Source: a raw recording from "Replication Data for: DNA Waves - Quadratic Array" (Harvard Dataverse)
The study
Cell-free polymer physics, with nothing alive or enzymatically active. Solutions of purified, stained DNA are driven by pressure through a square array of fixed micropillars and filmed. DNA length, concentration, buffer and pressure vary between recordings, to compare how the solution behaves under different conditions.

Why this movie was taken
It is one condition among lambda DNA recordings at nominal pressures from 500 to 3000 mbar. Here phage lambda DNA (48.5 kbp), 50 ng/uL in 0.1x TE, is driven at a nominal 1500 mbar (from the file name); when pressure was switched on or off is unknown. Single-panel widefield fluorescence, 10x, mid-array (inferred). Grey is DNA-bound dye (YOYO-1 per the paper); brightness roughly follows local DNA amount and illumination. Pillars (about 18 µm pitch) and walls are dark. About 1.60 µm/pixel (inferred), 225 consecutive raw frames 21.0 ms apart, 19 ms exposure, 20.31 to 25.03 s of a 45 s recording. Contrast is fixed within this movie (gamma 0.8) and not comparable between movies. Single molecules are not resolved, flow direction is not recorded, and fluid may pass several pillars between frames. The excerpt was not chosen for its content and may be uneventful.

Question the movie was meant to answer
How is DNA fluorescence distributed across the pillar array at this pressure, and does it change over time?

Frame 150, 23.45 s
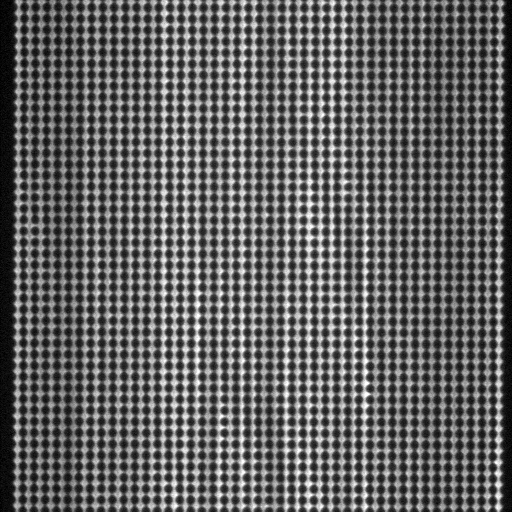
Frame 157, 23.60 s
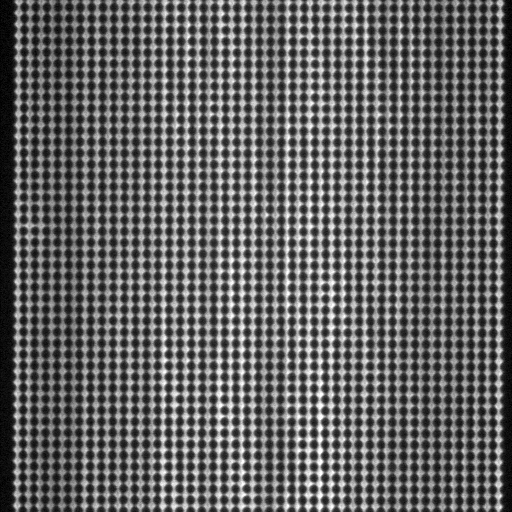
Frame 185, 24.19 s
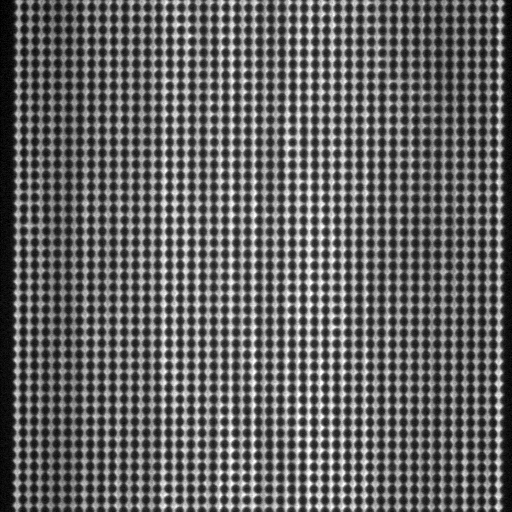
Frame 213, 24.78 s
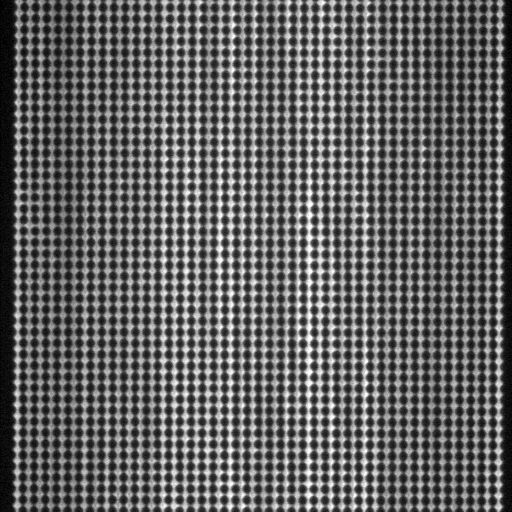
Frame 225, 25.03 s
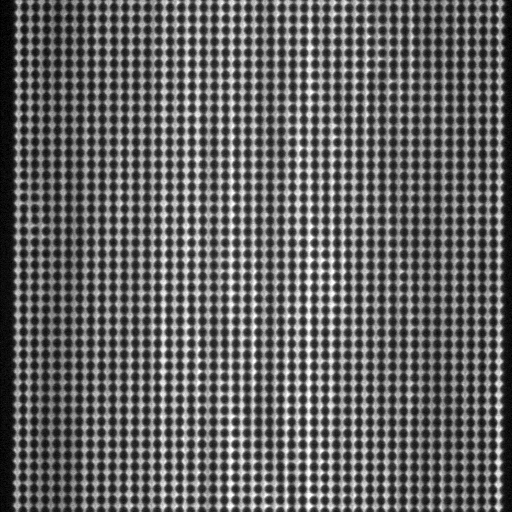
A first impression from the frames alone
A slanted line of gaps switches to a DNA-filled state within one frame and stays there. Seen: between 23.87 and 23.89 s several gaps on one slanted line brighten together by about 30 to 70% (notes), and the line is still visible at 24.48, 24.88 and 25.03 s. A few gaps beside it dim, while DNA in the adjacent lanes changes little. Known: lambda coils cannot diffuse over several lanes in 21 ms, and fluid in the lanes is renewed about every 80 ms. Inference: a group of slow zones changed state collectively, either by a flow switch between locally stable states or by capture of a clump that altered the local flow. A clump held in one gap does not by itself explain coordinated filling across about six lanes. This is the only lasting change in the excerpt.

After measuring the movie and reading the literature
Something probably lodges and redirects flow among pillars
In about a tenth of a second, 23 pockets between pillars in a flowing DNA solution brighten and stay bright, and all 23 are also bright in the one other recording of these pillars at higher pressure, as if something unseen had lodged there and diverted the flow.

What is not shown comes first. No lodged object is resolved, nothing was tracked into place, and the order of the recordings is inferred from file numbers. The change is seen; its cause is inferred.

The change is real, and there is one of it. Around frame 171, 23 of 176 gaps in a patch right of the midline brighten by more than 20% and stay so, against 0 of 1,848 elsewhere. Four equal-length windows from before the event give no such gap anywhere, and both halves of the later period show it. Lanes change by less than 10%, and global brightness is flat. Averaging did not create it: the bright gaps are visible in single frames. The excerpt does limit it, since only 51 frames follow.

The first reading needs two corrections. The mark has four parts around one spot, bright on one diagonal and dim on the other, not one slanted line. And it completes over about 4-7 frames, not one. A group of gaps about seven rows below flares one frame earlier and goes quiet, which suggests, from one instance, something arriving.

Two other movies show the same pillars. At 2000 mbar all 23 bright gaps are raised; at 1000 mbar none is. The 2000 mbar map correlates 0.93 with the change at this site, and the best of 1,054 placements farther than four pitches is 0.49. The dim gaps do not help: 12 of 14 are also low at 1000 mbar. In the shifted field, the one visible plug carries a static halo of bright and dim gaps across several pitches at both 500 and 3000 mbar. So a blocked throat can go with coordinated filling across lanes, which the first reader doubted, though its shape match here is only suggestive.

I favour capture of an aggregate or debris that diverts flow, at about 80%. A switch between flow states without capture stays at about 14%: a state needing more than 1000 mbar would fit the same two movies. High magnification of the site, a pressure cycle, or dilute tracers would decide, and none can be done here.

The source paper could not be read. The nearest paper opened, PMC10893274, reports steady patches in disordered arrays and no local pattern in averaged quadratic arrays. What is left as new is a single onset in an ordered array. Clogs redirecting flow are ordinary, so the interest is modest; the practical point is to mask this site when averaging.

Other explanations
1. Collective switch between flow states with nothing lodged, about 14%. For: no object resolved; sister papers report left/right switching and co-existing flow states. Against: one fixed centre, a preceding flare, no reversal in 51 frames, same pillars at 2000 mbar. Not excluded: a state that needs more than 1000 mbar would also be absent there and present at 2000, and steady patches in a disordered array reappear after pressure cycling. The deciding test, high magnification of the site or a pressure cycle, cannot be run here.
2. A pillar bending, breaking or detaching, about 4%. For: sudden and lasting. Pillar centres near the site change by -6% to +9%, beyond the -3.6% to +3.6% seen elsewhere; but these changes follow the surrounding gaps' sign and spread over many pillars, as blur from bright gaps would give. Outlines look unchanged.
3. A passing wave or shed clump without capture, about 1%. Against: 0 gaps change this much in any of four earlier windows, and it lasts.
4. Imaging or averaging artefact, about 1%. Against: confined site, flat global signals, visible in single frames.

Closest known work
Nearest opened: PMC10893274, same group, DNA in quadratic, hexagonal and disordered arrays. Same: dead zones between pillars gain and shed DNA; flow switches left and right; in disordered arrays steady patches persist and reappear after pressure cycling. Differs: those follow fixed pillar layout, and the quadratic array is said to average to no pattern. Left as new: one onset, in an ordered array, of a lasting local pattern.
PMC10603618 (opened in part): asymmetric vortex pairs from triangular pillars; no capture event in the passages read.
PMC9611613 (opened in part): long-DNA sorting arrays; larger gaps clog less; no flow map around a clog.
PMC7925673 (not opened; opening seen): clogging disturbs flow distribution in pillar-array columns, by computation; no DNA dead zones.
PMC12369462 (not opened; opening seen): progressive colloid clogging of porous media; not one sudden capture.

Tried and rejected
- Tracking an object before frame 170: scores in frames 159-171 (0.20-0.33) lie below the 95th percentile (0.35) of frames 1-160, so no track or speed is claimed (its printed x values carry a +345 pixel script error, so 733 means 388).
- Opaque plug in the throat: none.
- Flow direction from gap correlation: best lag-1 shift is zero in every movie; only weak upward lag-2 signals at 2000 and 3000 mbar.
- Left-wall anomaly as the same shape: best correlation 0.36-0.42, no better than chance windows.
- Pixel correlation with 2000 mbar without removing lane brightness is only 0.47, and with 1000 mbar 0.20; column-normalised gaps give 0.93 and 0.28.
- The same projection gives 0.22 at 1000 mbar and 1.14 at 2000 mbar, not 0 and 1.
- Using dim gaps as a marker: 12 of 14 are also below 1 at 1000 mbar.
- Part of a check failed on a script error and was rerun in a check.

